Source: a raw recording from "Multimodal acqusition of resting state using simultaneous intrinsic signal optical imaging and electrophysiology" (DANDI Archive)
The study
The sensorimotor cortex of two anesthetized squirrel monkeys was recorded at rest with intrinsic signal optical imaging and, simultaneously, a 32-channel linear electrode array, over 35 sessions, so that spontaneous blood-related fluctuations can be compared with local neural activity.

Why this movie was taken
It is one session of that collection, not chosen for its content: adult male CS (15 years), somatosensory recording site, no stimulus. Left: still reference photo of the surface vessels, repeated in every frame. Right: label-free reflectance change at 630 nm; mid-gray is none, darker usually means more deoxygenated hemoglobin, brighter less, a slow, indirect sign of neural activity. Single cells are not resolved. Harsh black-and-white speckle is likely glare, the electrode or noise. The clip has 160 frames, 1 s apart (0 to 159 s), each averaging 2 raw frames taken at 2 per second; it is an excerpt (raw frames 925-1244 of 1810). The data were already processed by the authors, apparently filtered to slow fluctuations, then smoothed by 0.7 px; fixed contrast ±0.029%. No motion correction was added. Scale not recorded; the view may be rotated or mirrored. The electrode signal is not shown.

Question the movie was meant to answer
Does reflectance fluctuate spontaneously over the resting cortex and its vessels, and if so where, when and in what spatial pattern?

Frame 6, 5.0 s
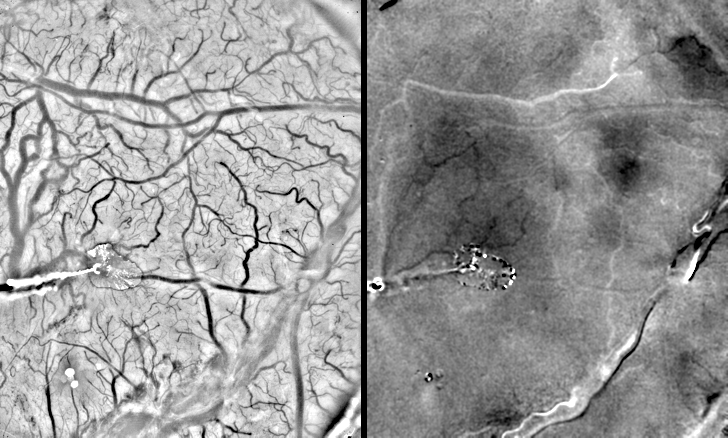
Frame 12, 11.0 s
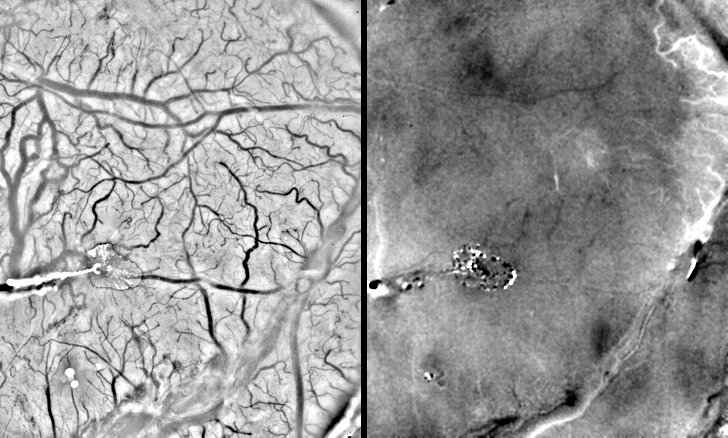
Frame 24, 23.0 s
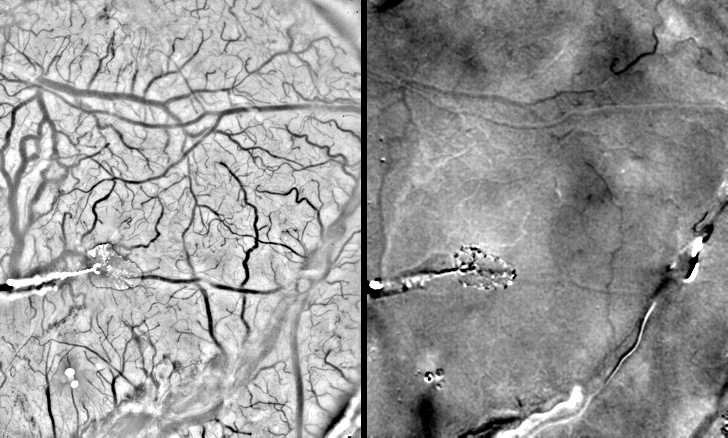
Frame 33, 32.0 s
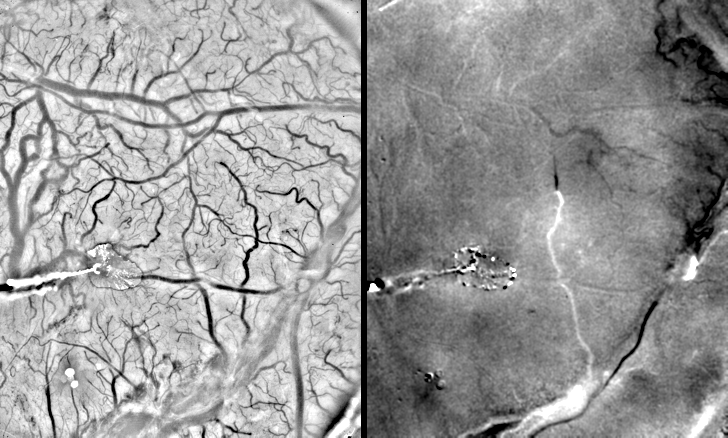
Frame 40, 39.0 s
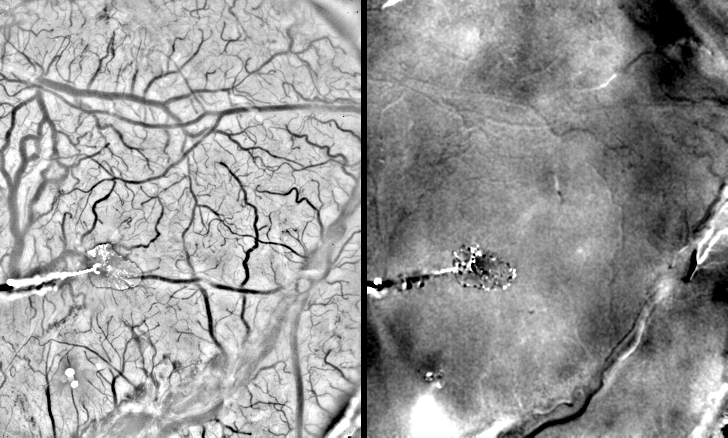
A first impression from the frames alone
The hooked tributary seems to match the trunk side in some episodes and the outer stretch in another. Seen: the polarity boundary is always at this junction. The hook is bright with the trunk side while the outer stretch is darker at 4-5 s and 135 s, and dark with the trunk side while the outer stretch is bright at 13 s. At 22-23 s, however, the hook is strongly dark together with the outer stretch, and the trunk-side stretch next to the junction is near neutral. At 127 s the outer stretch is bright and the trunk side dark. Inference: a plain confluence, with the hook dominating downstream blood, explains the first group. The 22-23 s state fits less well and suggests that the hook's blood sometimes leaves through the outer stretch, or that the dark front had just reached the junction. The hook's polarity can therefore help separate a confluence from a flow divide, a test the notes did not use.

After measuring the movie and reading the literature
A small vessel's signal switches between two arms
In one recording of a resting, anesthetized monkey's brain surface, the slow brightness changes of one small hooked vessel matched one arm of the vessel it joins in some episodes and the other arm in others, as if its blood changed outlet, although blood flow was not measured.

No flow was measured, so a change of outlet is an inference. What is seen comes from one junction in one 160 s clip.

A small hooked vessel joins the middle of a longer vessel on the squirrel monkey's cortex. Measured against the tissue beside it, its brightness matches the trunk arm only in five of nine extrema, the outer arm only in three and both in one. Typical cases are 4 and 13 s (trunk) and 22 s (outer). Without subtracting the tissue the alternation is weaker: both arms match in six of ten. At 135 s the outer arm is neutral rather than dark.

From 118 to 126 s the trunk arm is bright first and then fades below neutral tissue while the outer arm brightens. The hook is bright throughout in raw values, but barely brighter than its tissue, so this handover is suggestive only.

The reader asked whether one fixed mixture of hook and outer arm predicts the trunk. It does not: the outer arm gets zero weight, even with wide lags. I then tested the main rival, a hook that always feeds both arms with independent signals added. It seldom gives such exclusive matching (p 0.047 or less in all five backgrounds), but two-way switching is only borderline in three of five (p 0.066-0.090). A circular-shift test was also mixed (0.137 to below 0.001). The two arms oppose each other here, while arms at two ordinary side branches move together.

The idea that a dark front had just reached the junction at 22 s does not fit: the hook was dark from 10 s and the front moved outward, ahead of the tissue. A second, bright front showed no such lead, and average lags near the junction are inconsistent.

Another session of the same animal shows the same junction. There the hook pairs with the outer arm in eight of ten extrema and never with the trunk. The outer outlet repeats; switching does not (0 of 1 testable movies).

My reading, about 50%, is a tributary beside a movable divide in a vein with two drains. Fixed splitting is about 23%, tissue signal about 13%. The movie is a filtered, averaged excerpt (320 of 1810 raw frames); filter undershoot may exaggerate reversals but would not make equal arms oppose.

The record does not mention this. The nearest paper opened, PMC11931294, shows vein responses to movement; a resting tributary alternating between arms was not found in ten searches. Speckle imaging or red-cell tracking would settle it.

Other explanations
- Fixed split (about 23%): the hook always feeds both arms and unseen inflows add their own signals. For: raw hook correlates with both arms (0.78, 0.83); raw swing in coupling is ordinary (p=0.28); two-way switching has p of 0.066-0.090 in three of five backgrounds. Against: exclusive matching p 0.047 or less in all five, and opposed arms.
- Local tissue signal shaping each arm, or created by flank subtraction (about 13%). For: tissue fronts are real and the raw event count is weak. Against: sharp step at the branch point, vessel dark across bright tissue at 22-26 s, same answer with high-pass filtering.
- Confluence into the trunk (about 7%): a constant hook-plus-outer mixture fails, but unseen tributaries or flow-dependent weights were not excluded.
- Arterial diameter change by segment (about 6%): vessel type unproven; same-sign vessel and tissue signal (r=0.90) leans to vein.
- Two overlapping vessels in the hook: one seen; resolution limited, about 1%.
- Display or motion artefact: about 0.7% of pixels clipped at each end; not enough to swap arms.
- Filtering and excerpting: the movie is the authors' filtered signal, averaged over pairs of 0.5 s frames, and covers 320 of 1810 raw frames. Filter undershoot could exaggerate a bright arm turning dark, as at 124-126 s, but the same linear filter on equal arm signals cannot make them oppose. It is a 2-D surface view, so overlap at depth is possible. The other 82% of the session was not seen, so frequency is unknown.

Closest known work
Nearest opened: PMC11931294 (passages read), optical imaging of mouse pial, draining and meningeal veins. Same: surface veins change in their own way, seen without flow tracking. Differs: locomotion-evoked blood volume in awake mice; the passages found do not mention flow direction or a tributary changing outlet. Left as new: one tributary's signal alternating between the two arms of its junction, at rest.
PMC12411274 (passages read): mouse deep-draining venules. Same: venous convergence defined by flow direction. Differs: no switching in the passages found.
PMC9714680 (abstract only): penetrating-vessel flow during spreading depolarization; different stimulus.
PMC8980479 (abstract only): bridging arterial collaterals after blockage.
Flow reversal after experimental venule occlusion is a lead from memory; checks did not return it, so it was not compared and could reduce the novelty.

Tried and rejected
- Lagged confluence: fails for the trunk. The raw outer fit of R2 0.92 rests on the thin right tributary, which mostly reports local tissue; 0.53 minus flank.
- Front direction as proof that the outer arm reverses: raw fronts run both ways, but tissue often does the same and inward ones vanish after subtraction. Not claimed.
- Swing in coupling as evidence: a control branch swings as much (raw up to 1.60, minus flank 1.79), so dropped.
- Control branches by event count: sb568 gives 3-5 exclusive to one arm, at most 1 to the other, of 6; sb500 mostly both or neither, at most 1 exclusive to each arm. Exclusive matching to one arm is therefore not special; the two-way alternation and opposed arms are.
- SIFT unavailable; ORB registration worked.

